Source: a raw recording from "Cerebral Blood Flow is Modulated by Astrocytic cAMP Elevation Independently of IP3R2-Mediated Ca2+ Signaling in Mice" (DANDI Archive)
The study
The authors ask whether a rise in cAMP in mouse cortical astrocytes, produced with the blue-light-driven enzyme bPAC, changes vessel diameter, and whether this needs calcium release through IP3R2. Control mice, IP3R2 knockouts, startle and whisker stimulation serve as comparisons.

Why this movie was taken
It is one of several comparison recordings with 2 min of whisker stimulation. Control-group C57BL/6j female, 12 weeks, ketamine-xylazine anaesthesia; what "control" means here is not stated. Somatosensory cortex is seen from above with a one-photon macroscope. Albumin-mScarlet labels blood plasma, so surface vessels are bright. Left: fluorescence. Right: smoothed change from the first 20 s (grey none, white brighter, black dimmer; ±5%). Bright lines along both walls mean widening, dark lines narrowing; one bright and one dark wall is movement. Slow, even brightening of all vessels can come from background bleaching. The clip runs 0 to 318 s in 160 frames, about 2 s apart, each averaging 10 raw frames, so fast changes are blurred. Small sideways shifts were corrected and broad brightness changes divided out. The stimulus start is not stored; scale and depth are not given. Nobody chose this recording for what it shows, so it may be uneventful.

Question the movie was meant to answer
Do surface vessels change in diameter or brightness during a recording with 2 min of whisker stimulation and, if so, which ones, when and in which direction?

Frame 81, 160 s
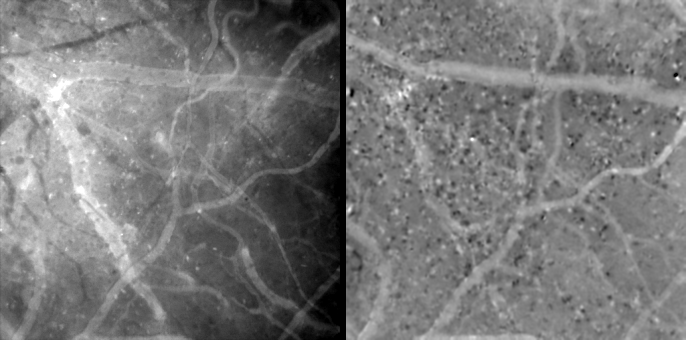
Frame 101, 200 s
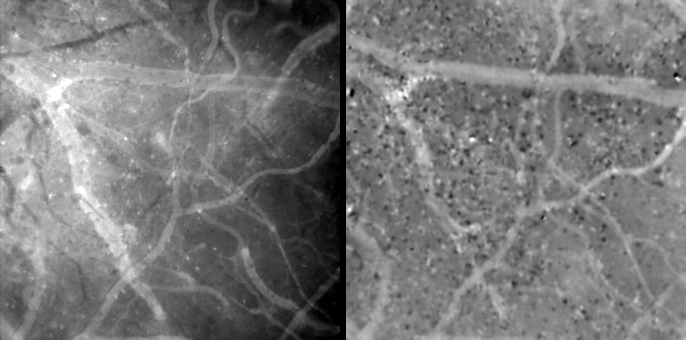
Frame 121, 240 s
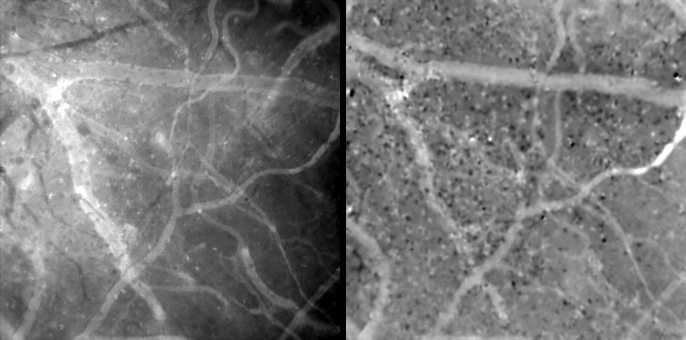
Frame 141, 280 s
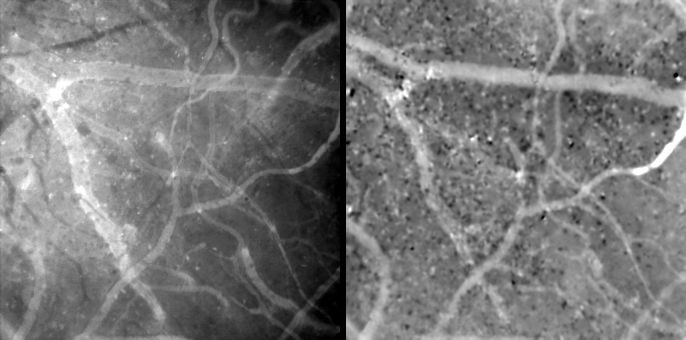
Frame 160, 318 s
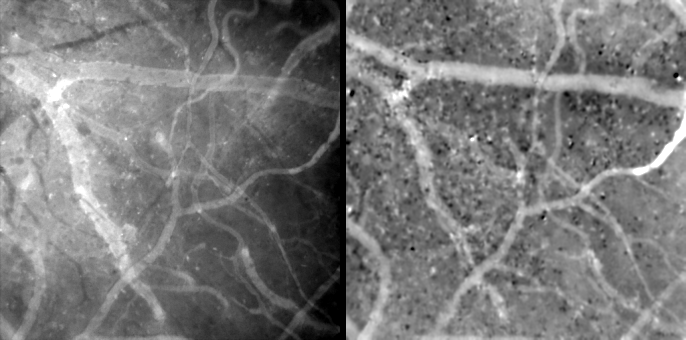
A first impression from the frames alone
The late plasma-rich stretch of artery ends at a front that stays fixed at a branch point. Seen: from about 226 s the outer segment brightens beyond the display limit, but the strong gain stops at the bend in every later frame and never travels into the inner stretch, which stays only modestly bright. The notes attribute most of the gain to fewer red cells. Established: moving blood would carry red-cell-poor plasma past the bend within seconds. Inference: a front that stays put for about 90 s could mark a watershed, where blood from the outer segment meets blood from the trunk side and both leave by side or diving branches, as can happen in pial anastomoses. The alternatives are a local change of muscle tone that stops at the bend, a lumen tilting out of focus there, or percentages inflated by the dim edge of the field. The notes describe the drop but do not explain why it does not move.

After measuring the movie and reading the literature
A blood boundary stays fixed at a vessel branch
In one brain-surface vessel of one anaesthetised mouse, a stretch became much brighter with labelled plasma but the strong change stopped abruptly at a small side branch for over a minute, as if two streams of blood met there, although the direction of flow was never measured.

Untested first: no red-cell direction or flux could be measured, and the vessel's class is unknown. What follows concerns one event in one vessel, in 1 of 5 albumin movies.

Moving blood passes a branch point quickly, so a composition boundary that stands still needs explaining. The pixels confirm one. In background-subtracted raw units the outer stretch gains about 590 by the end, the vessel just past the side branch about 175. The fall takes about 5 px and its midpoint has an SD of 0.5 px over frames 119-160. A smaller brightening at 72-84 s stops at the same pixel, although the difference disappears at 108-156 s. Background hardly changes, shifts are at most 0.1 px, and width changes little and similarly on both sides.

Could processing have made it? Averaging 10 frames blurs fast motion and may alias heartbeat or breathing into the ripples, but cannot fix a step at a branch. Dividing out broad brightness acts far more coarsely than 5 px (inference). The whole recording is shown, so excerpting is not at issue. The right panel clips at 5%, so I used the left.

Fast flicker of the outer lumen tells more. It fills the outer stretch within one frame, arguing against a stalled plug. Over 226-314 s it falls to 4% about 8 px past the branch. In 270-314 s the side branch follows it at r 0.82, a value reached by 0 of 487 control lines, while the inner vessel shows r 0.05, or up to 0.25 with faster filters. At 150-226 s the inner vessel had shared it (r 0.74).

The likeliest reading (0.6, inferred) is a vessel fed from both ends, the streams meeting at an outlet branch, with the outer stream losing red cells. Evidence against: the branch's slow gain is only 34% against about 120% outside; at 226-270 s the step existed while the branch was uncoupled and the inner vessel still coupled; at 64-100 s all three shared the ripples. A full divide is thus supported only for the last 45 s or so, in windows chosen afterwards (shift-test p 0.014). A mirror-image venous junction remains possible, and any role of the whisker stimulus is unknown because its start is not stored.

Four other movies show no fixed boundary by eye; in one, a boundary moves. Nearest known: converging, near-zero, oscillating flow in pial collaterals (PMC6695737). What remains new is a plasma-rich front pinned at a branch without occlusion. The source paper could not be opened; its record does not mention this. Line scans on both sides and in the branch would decide.

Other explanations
1. Confluence/dilution at the junction, or a mirror-image venous geometry (0.17). For: vessel class unknown; zero lag gives no direction. Against: the branch is thin and gains little, so it can hardly dilute or supply a full-width lumen within 5 px.
2. Stalled or dead-end plasma column ending at the branch (0.09). For: fixed end, near-plasma brightness, weak slow gain in the branch. Against: 20-40 unit ripples over the whole stretch, later in the branch too.
3. Plasma skimming with through-flow (0.07). For: a branch sits at the step. Against: a fine branch could not take most of the excess plasma; ripples fall to 4% about 8 px past it.
4. Local muscle tone (0.03): widths change similarly on both sides.
5. Optical causes: focus, dim edge, two overlapping vessels (0.04). The step survives in absolute units and shifts are at most 0.1 px; overlap of two vessels at that point cannot be fully excluded.

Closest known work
Nearest: PMC6695737 (opened, passages): pial collaterals between arterial trees have converging baseline flow, near zero, oscillating to and fro about 1-10 times a minute, with penetrating arterioles branching from them. Same: two streams meeting in an unobstructed mouse pial vessel, with slow switching. Left as new: a plasma-rich front pinned at one branch mouth for over a minute, and the late shift of ripple sharing to that branch.
PMC7067739 (opened, passages): low or absent flow in ACA-MCA anastomoses before stroke, reversal after occlusion in rats; no occlusion here.
PMC6277127 (opened, passages): simulated uneven hematocrit and plasma skimming; no fixed front.
PMC4245213 (opened, passages): thinned-skull pial flow imaging; no such boundary in passages read.
PMC11526934 (opened, passages): reversal in MCA branches after stroke.
PMC10487464 (opened, passages): same label, diameter only.
PMC1324794 (recalled lead, not in the collection): untested.

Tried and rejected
A hand-picked centreline ran off-centre in the inner stretch and gave meaningless ratios; replaced by a ridge trace. A ray sweep missed the side branch because its origin was offset; replaced by a straightened profile whose late ripple peak lies on the branch (slope 0.27; flanks mostly under 0.1). Regressing the branch's slow signal on outer and inner was indecisive because all vessels share a slow rise. Lag along the outer stretch cannot be resolved. Alternative windows, filters, frame differences, random control lines and circular shifts were run before filing: the late pattern held with all filters, but residual inner coupling of about 0.25 appeared with the faster ones, and the side branch was coupled to the outer stretch at 36-100 s too, so it is not a simple one-way handover.

